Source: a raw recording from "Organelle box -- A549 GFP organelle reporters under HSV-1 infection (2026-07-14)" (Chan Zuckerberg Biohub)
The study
Live A549 human lung adenocarcinoma cells, each well carrying one GFP-tagged organelle marker, are left uninfected or given mCherry-tagged herpes simplex virus 1 (HSV-1) at MOI 3 and imaged on a spinning-disk confocal every 3 h.

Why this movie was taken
It is one of 32 infected fields (wells C5, D5) with this marker; 18 uninfected fields (A5, B5) are the controls. The collection surveys organelle reporters with and without virus; this field was not chosen for what it shows. Four panels show one field: top left, GFP-PNPLA2 (a marker for lipid droplets), a maximum projection that may not span the cells' whole depth; top right, label-free phase, one plane; bottom left, the virus's mCherry, which fills infected cells, one plane; bottom right, Hoechst (DNA), one plane. Six frames, at 0, 3, 6, 9, 12 and 15 h after virus was added; 0.351 µm per pixel. Cells can move, divide or detach unseen between frames. Fluorescence is reduced in size and shown at fixed contrast with gamma 0.7; the brightest parts can saturate. Bleaching, drift and focus are uncorrected.

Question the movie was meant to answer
Do the GFP-PNPLA2 signal, cell shape, viral mCherry and Hoechst-stained nuclei change over 15 h after virus is added, and if so when and in which cells?

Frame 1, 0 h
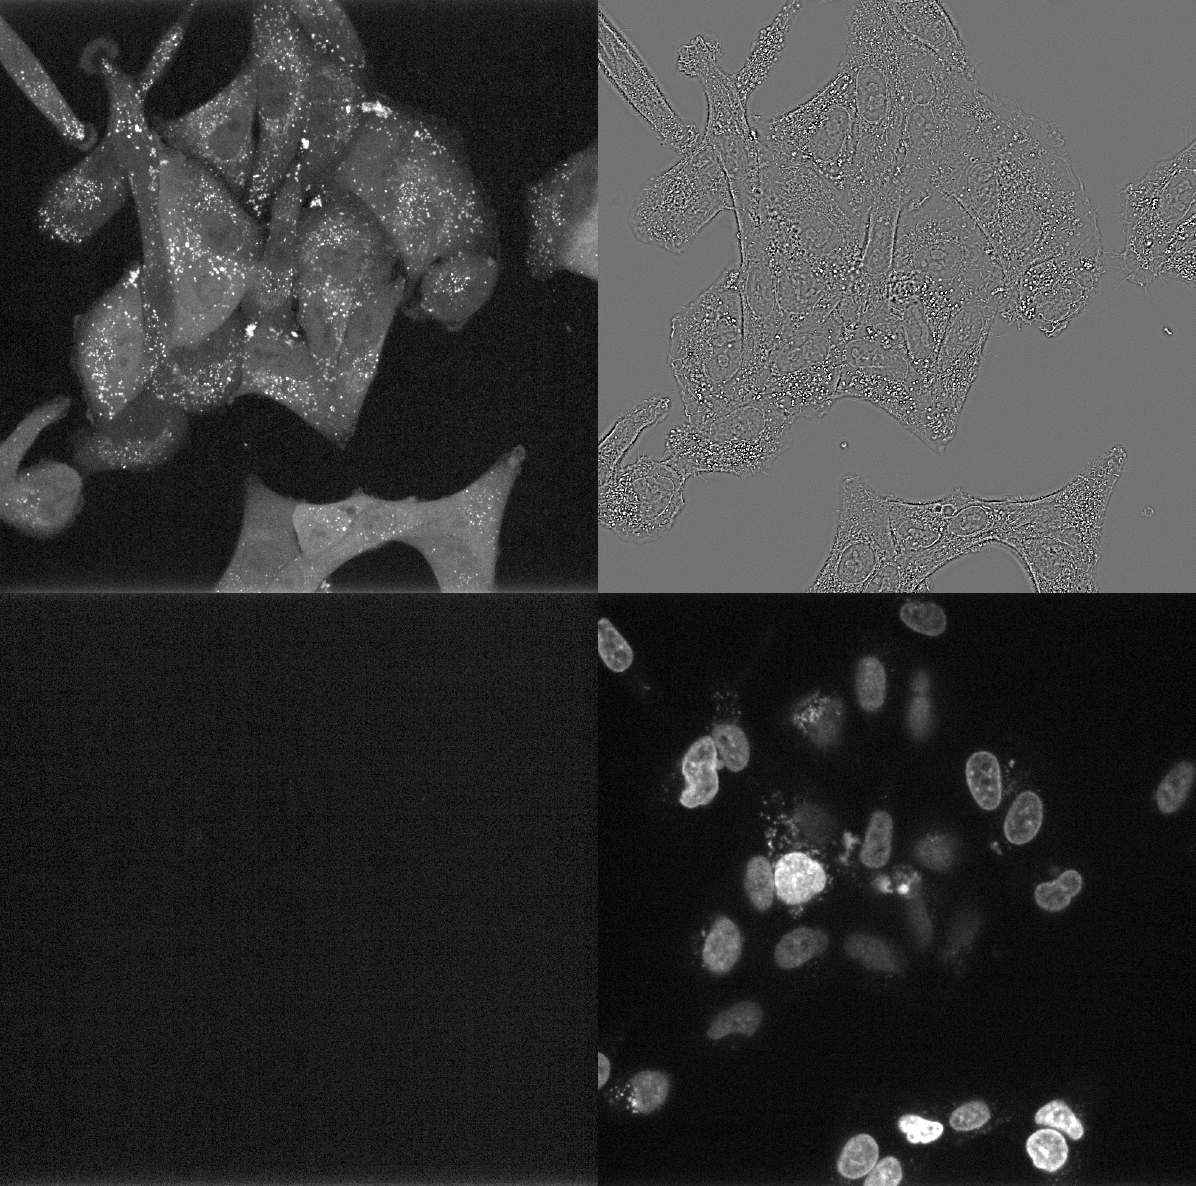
These A549 lung epithelial cells store spare fatty acids as triglyceride in lipid droplets, and PNPLA2 (ATGL) is the lipase that starts releasing them. The enzyme binds droplet surfaces, so its GFP fusion reports where the lipase sits rather than how much fat is stored or how fast it is broken down. HSV-1 is known to deliver its genome to the nucleus, where it transcribes and replicates DNA, assembles capsids and reorganises host chromatin. The experiment asks whether the lipase's distribution, cell shape and nuclei change as the virus's mCherry appears.

At 0 h the cells show no detectable viral expression: mCherry is at background everywhere, as expected before incoming genomes have been transcribed and reporter made, so infected cells cannot yet be identified. The cells are attached and spread, most in an overlapping island with a few elongated cells around it. PNPLA2 forms many cytoplasmic puncta, probably on droplets, over a diffuse pool. Cells already differ: those in the island are rich in puncta, whereas the bridging group below it has a stronger diffuse pool and fewer puncta. Most nuclei are smooth ovals with textured chromatin; a few are lobed or especially bright, so such features alone will not indicate infection.

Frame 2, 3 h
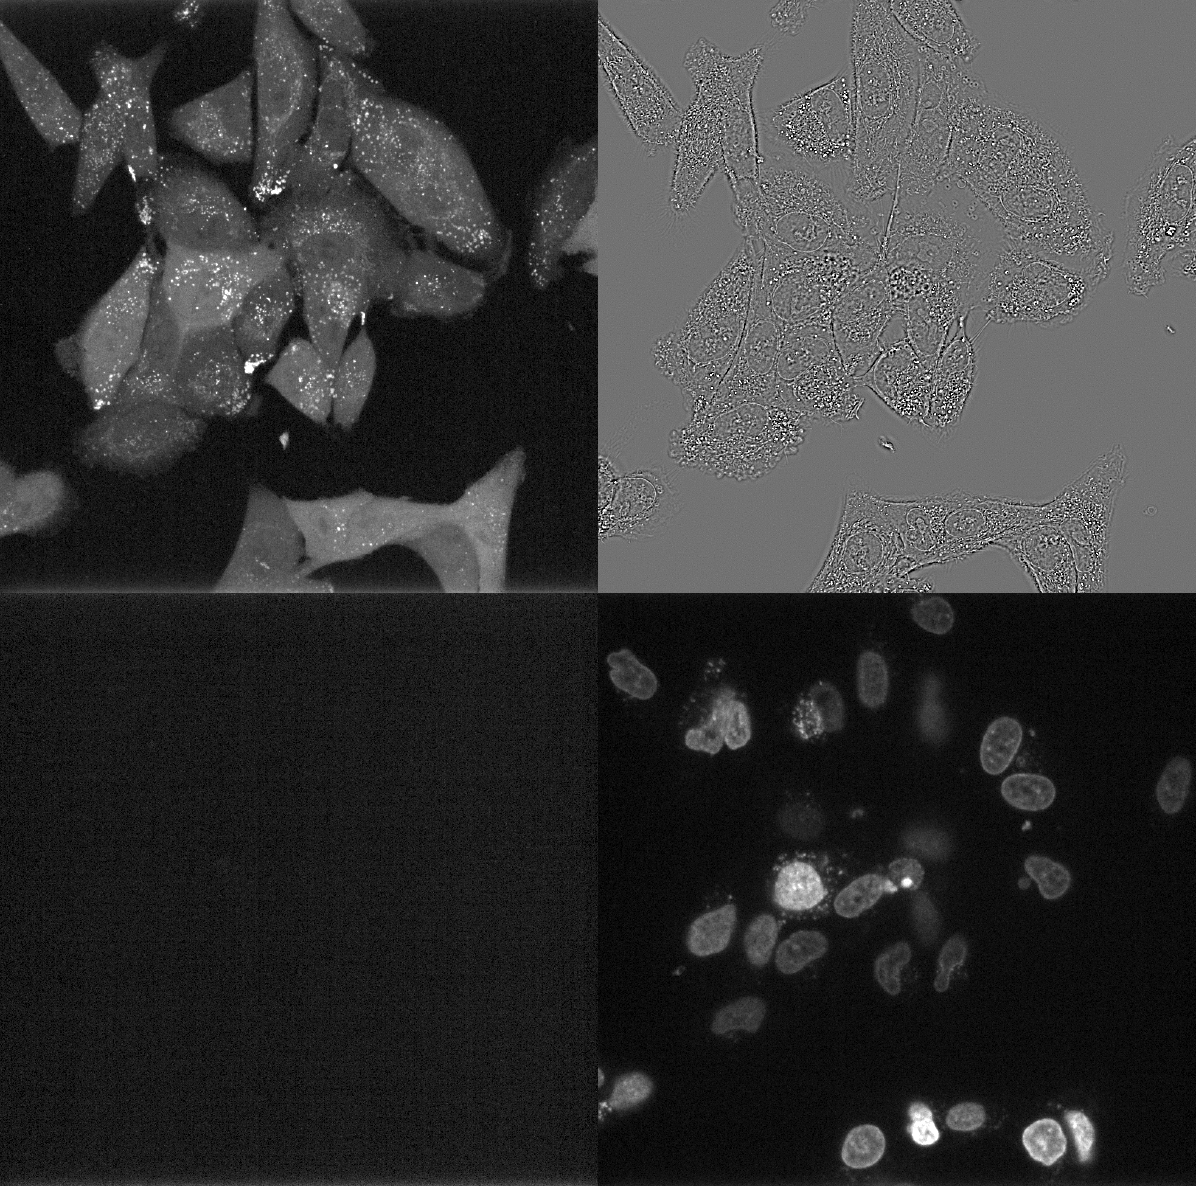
The virus is still silent by its reporter: mCherry stays at background in every cell, so infected cells cannot yet be picked out. In other work viral transcription-factor foci are already in nuclei by 2 h (PMC6832731). Early transcription could be under way here, since reporter must still be made and mature before it shows.

What visibly changes is the host cells' arrangement. Cells in the island crawl past one another and pull apart, opening gaps at its upper and lower edges, while the bridging group keeps its stretched shape. The area covered by cells falls about 8%. Ordinary A549 motility can explain the crawling, but two of three uninfected fields gain area over these hours and one loses about 5%, so an early response to the virus or its inoculum is possible.

PNPLA2 puncta become sparser in the island, with bright clumps at some tapered ends and contacts. Uninfected fields also lose puncta and carry such clumps, so this need not be viral; bleaching, focus or cell thickness could contribute. Nuclei shift with their cells and keep textured chromatin. Hoechst is weighted slightly more to their edges than at 0 h, which focus alone could produce, and no clear margination is seen.

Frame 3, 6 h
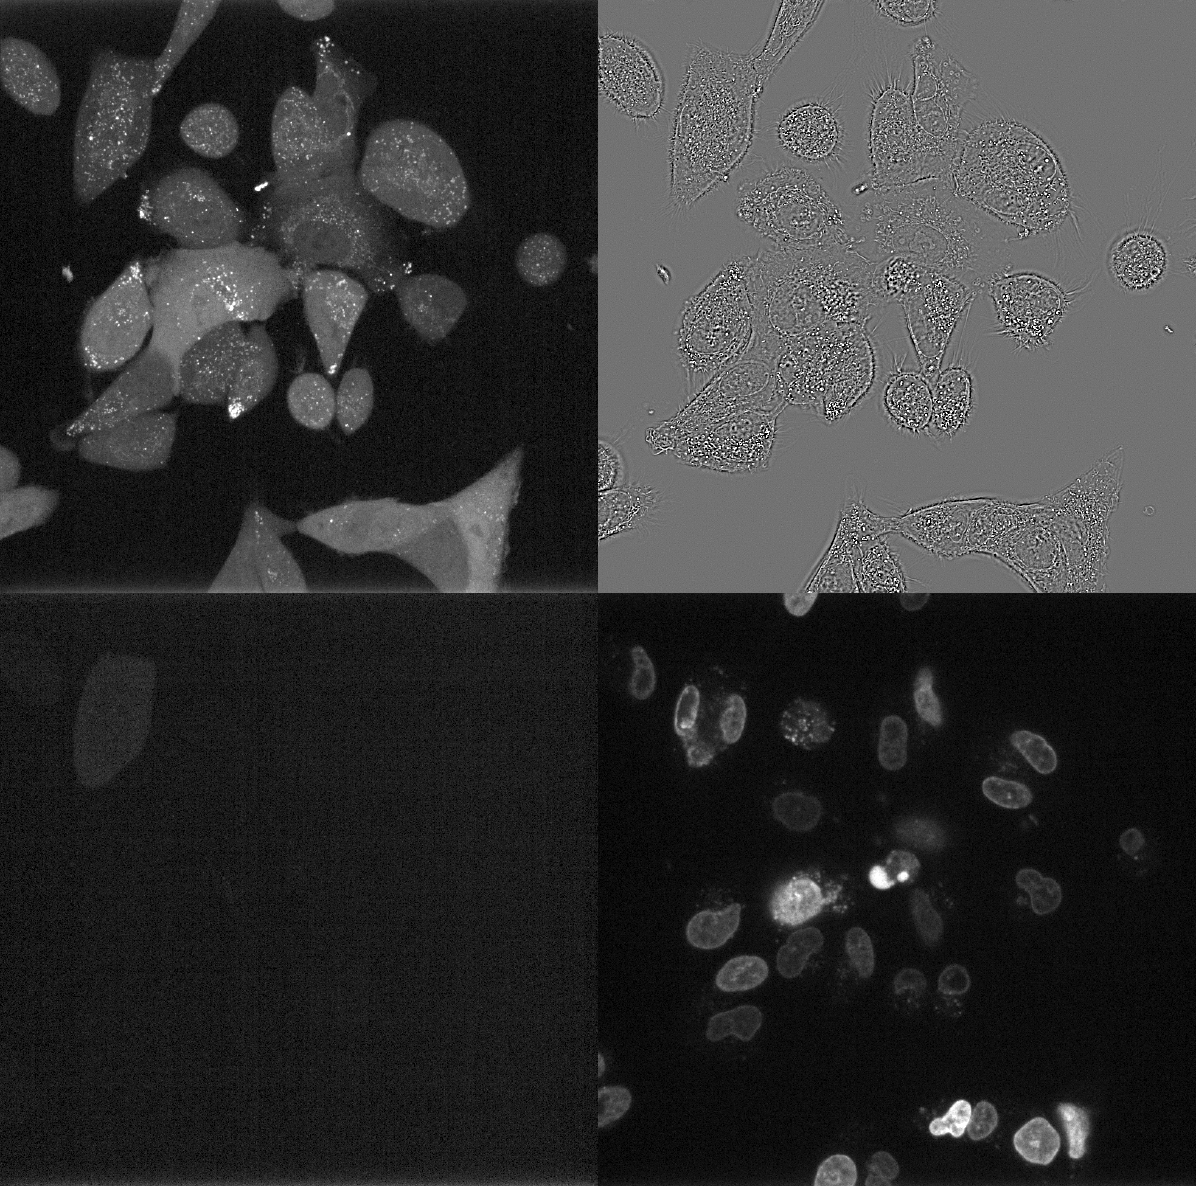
The first infected cell now reports viral expression: the large, broad cell with several nuclei near the top left of the island shows faint, even mCherry, and its far-left neighbour is just above background. Reporter has only begun to accumulate, so dark cells may still be infected.

The larger change is loss of spreading. Many island cells shorten into ovals or spheres, leaving thin retraction fibres, most clearly in the pair below the island and the isolated cells. Cell cover is now about a quarter below its 0 h value, whereas uninfected fields gained 5–32%, so the retraction goes with infection rather than with imaging. Their nuclei are not condensed into mitotic chromosomes, so division does not explain it. HSV-1 is known to alter cytoskeleton and adhesion, which probably acts here before reporter is visible. The mCherry-positive cell and bridging group remain spread, so rounding and reporter are not coupled cell by cell.

PNPLA2 puncta persist, crowded into smaller outlines; one elongated cell withdraws from its PNPLA2-rich tip, apparently leaving a bright remnant behind. Chromatin margination has begun: about eight of twenty measurable nuclei have bright Hoechst rims, including the far-left cell, the right cell of the pair and, weakly, the upper-right cell. Uninfected nuclei show no such rims, so several mCherry-dark cells are probably already infected.

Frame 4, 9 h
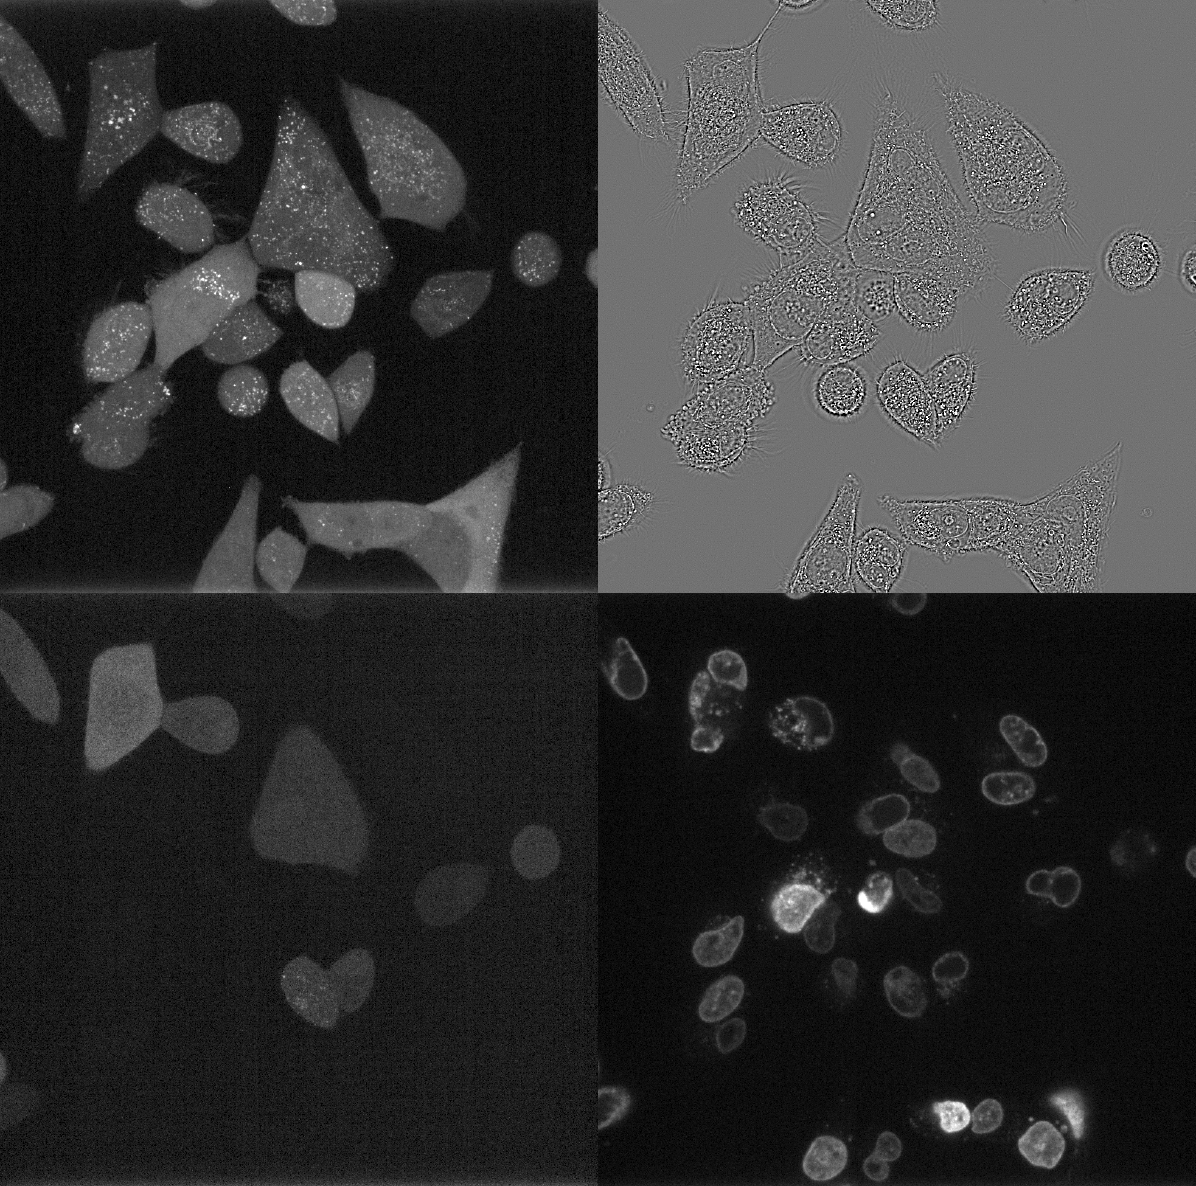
Viral gene expression has spread from one clearly positive cell to about ten, so infection is advancing out of step across the field. The multinucleated cell remains strongest, its far-left neighbour is now clearly positive, and weaker mCherry fills its right-hand neighbour, the large triangular cell, the pair below the island and two isolated cells. The bridging group and much of the island remain dark. Different entry times or genome doses probably explain this spread; in other work onset of HSV-1 expression varies by more than 3 h between cells in a standard infection (PMC5671993).

Several positive nuclei, including the far-left and paired-lobe ones, now have dim interiors and sharp Hoechst rims. That fits host chromatin pushed outward by viral replication compartments. Rims also sharpen in a few dark cells, notably the upper-right one. Because uninfected nuclei almost never look like this, those cells are probably infected ahead of detectable reporter: the right cell of the pair was rimmed at 6 h and gains mCherry only now.

The field keeps losing cell cover, yet rounding is reversible in single cells: the pair and the multinucleated cell's neighbour have partly respread while gaining mCherry, whereas a dark cell below the island has rounded.

PNPLA2 puncta persist in positive cells. In the multinucleated cell they gather centrally, perhaps because droplets cluster there, but positive cells share no pattern.

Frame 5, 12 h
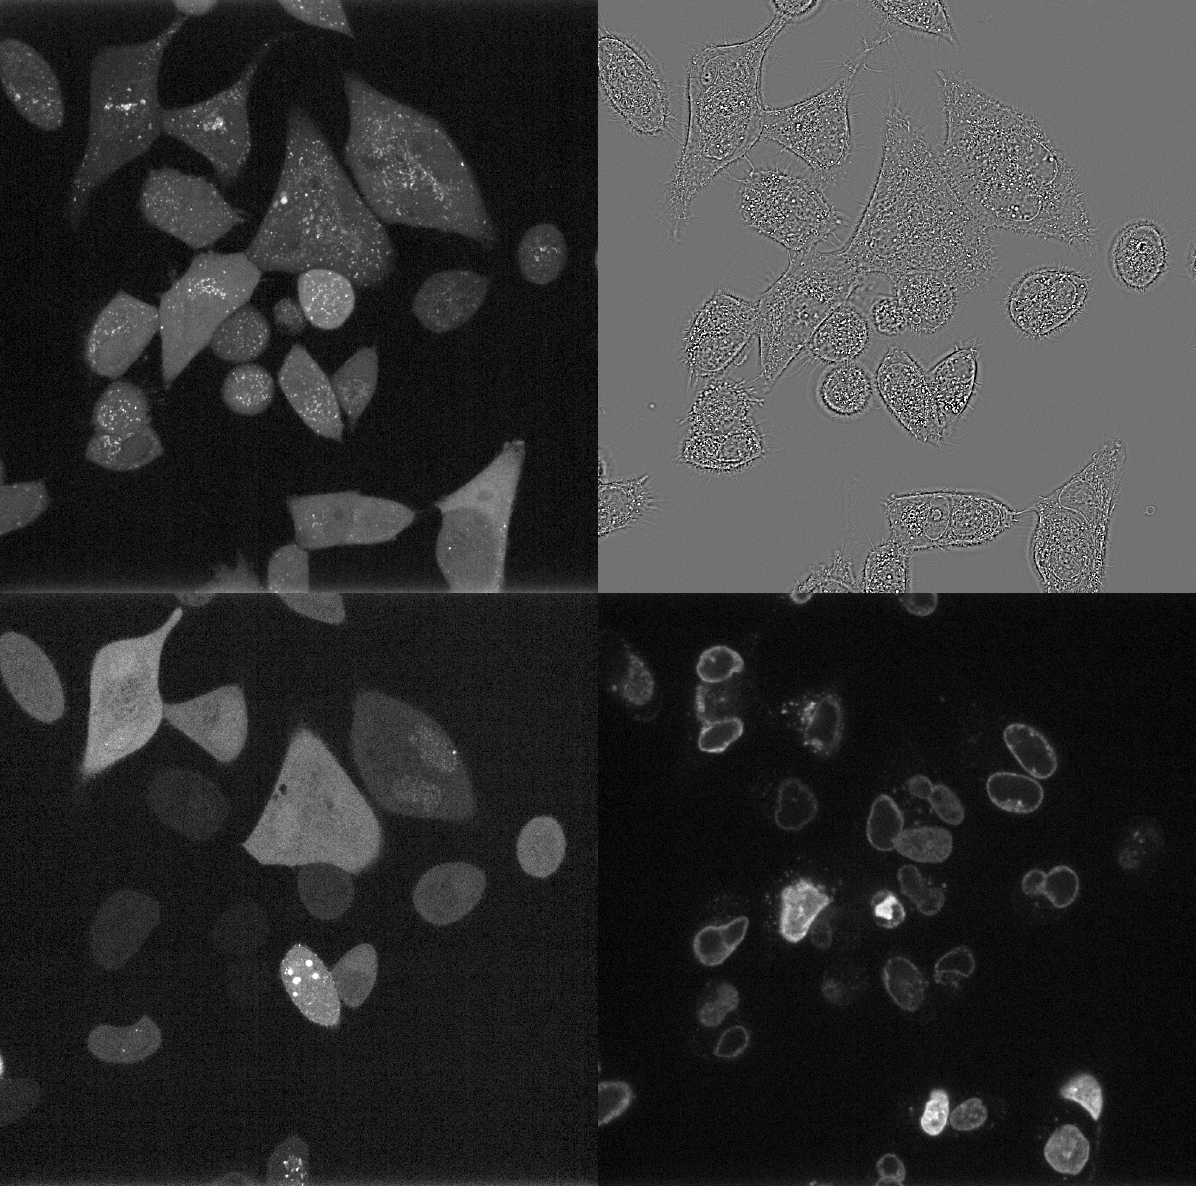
Viral gene expression keeps rising within cells as well as reaching new ones. mCherry rises sharply in the triangular cell, the multinucleated cell and its right-hand neighbour, and appears in the large upper-right cell, several island cells and a small bottom-edge cell that lay beside the bridging group's left end. The bridging group's middle and right-hand cells stay dark; they have parted, leaving a thin strand.

In the upper-right cell, granular mCherry overlies both nuclei, whose interiors have dimmed to leave sharp Hoechst rims. The bottom-edge cell also carries bright mCherry granules inside its rimmed nuclei, and the large mCherry globules in the left cell of the pair lie within or at the edge of its nuclear outline. Reporter is therefore probably collecting in or beside nuclear viral compartments, or in nuclear protein aggregates, rather than in cytoplasmic vesicles. Filled, textured nuclei in the dark bridging cells strengthen the link between infection and chromatin margination.

PNPLA2 puncta now gather centrally in the multinucleated cell, its neighbour and, less tightly, the upper-right cell. Puncta stay scattered in the triangular cell and cluster in a dark island cell, so infection alone does not explain it. The neighbour respreads and extends a process while the far-left cell shortens, so shape still does not track mCherry cell by cell.

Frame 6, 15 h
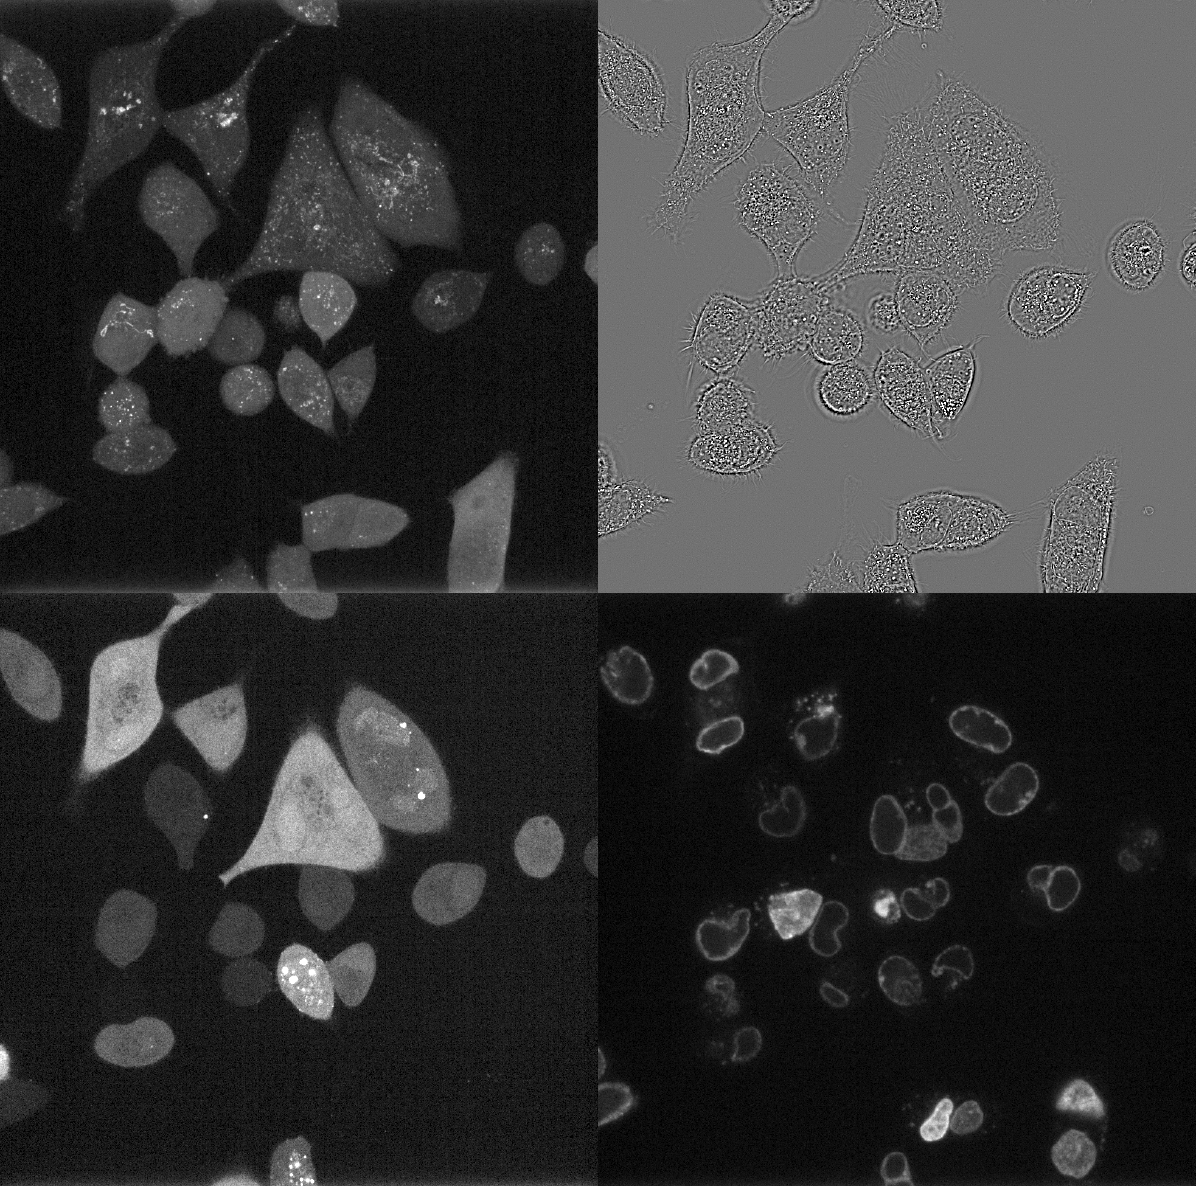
Infected cells keep building viral protein, and more join late. mCherry rises clearly in the triangular and upper-right cells and in the left cell of the pair, while two round island cells become clearly positive. Nuclear enrichment is now clearer: smooth in two rimmed nuclei of the triangular cell, patchy and with bright spots in those of the upper-right cell, and the pair's globules persist inside the nuclear outline. This supports reporter entry into nuclei. A third nucleus within the triangular cell's outline stays filled and textured although it too contains mCherry, so margination is not uniform even there.

PNPLA2 gathers beside the nucleus in more positive cells, including the isolated right-hand cell, and forms brighter strands in the left island cell. Such thick strands recur in another infected well and are absent from three uninfected fields, so infection may promote them. In the multinucleated cell and its neighbour, these clusters overlie small gaps in mCherry, as expected if packed droplets or vesicles exclude soluble reporter. The triangular cell shows similar gaps while its puncta stay scattered, so droplets need not be the only cause.

The mCherry-dark central island cell contracts, disperses its PNPLA2 cluster and keeps a filled nucleus, whereas the triangular cell extends a process; rounding remains uncoupled from expression. The bridging group has separated; its middle and right-hand cells are still dark with filled nuclei. No lysis or obvious cell fusion is visible. A small dark island cell with condensed Hoechst looks apoptotic, but a bright Hoechst body was present there from 0 h.

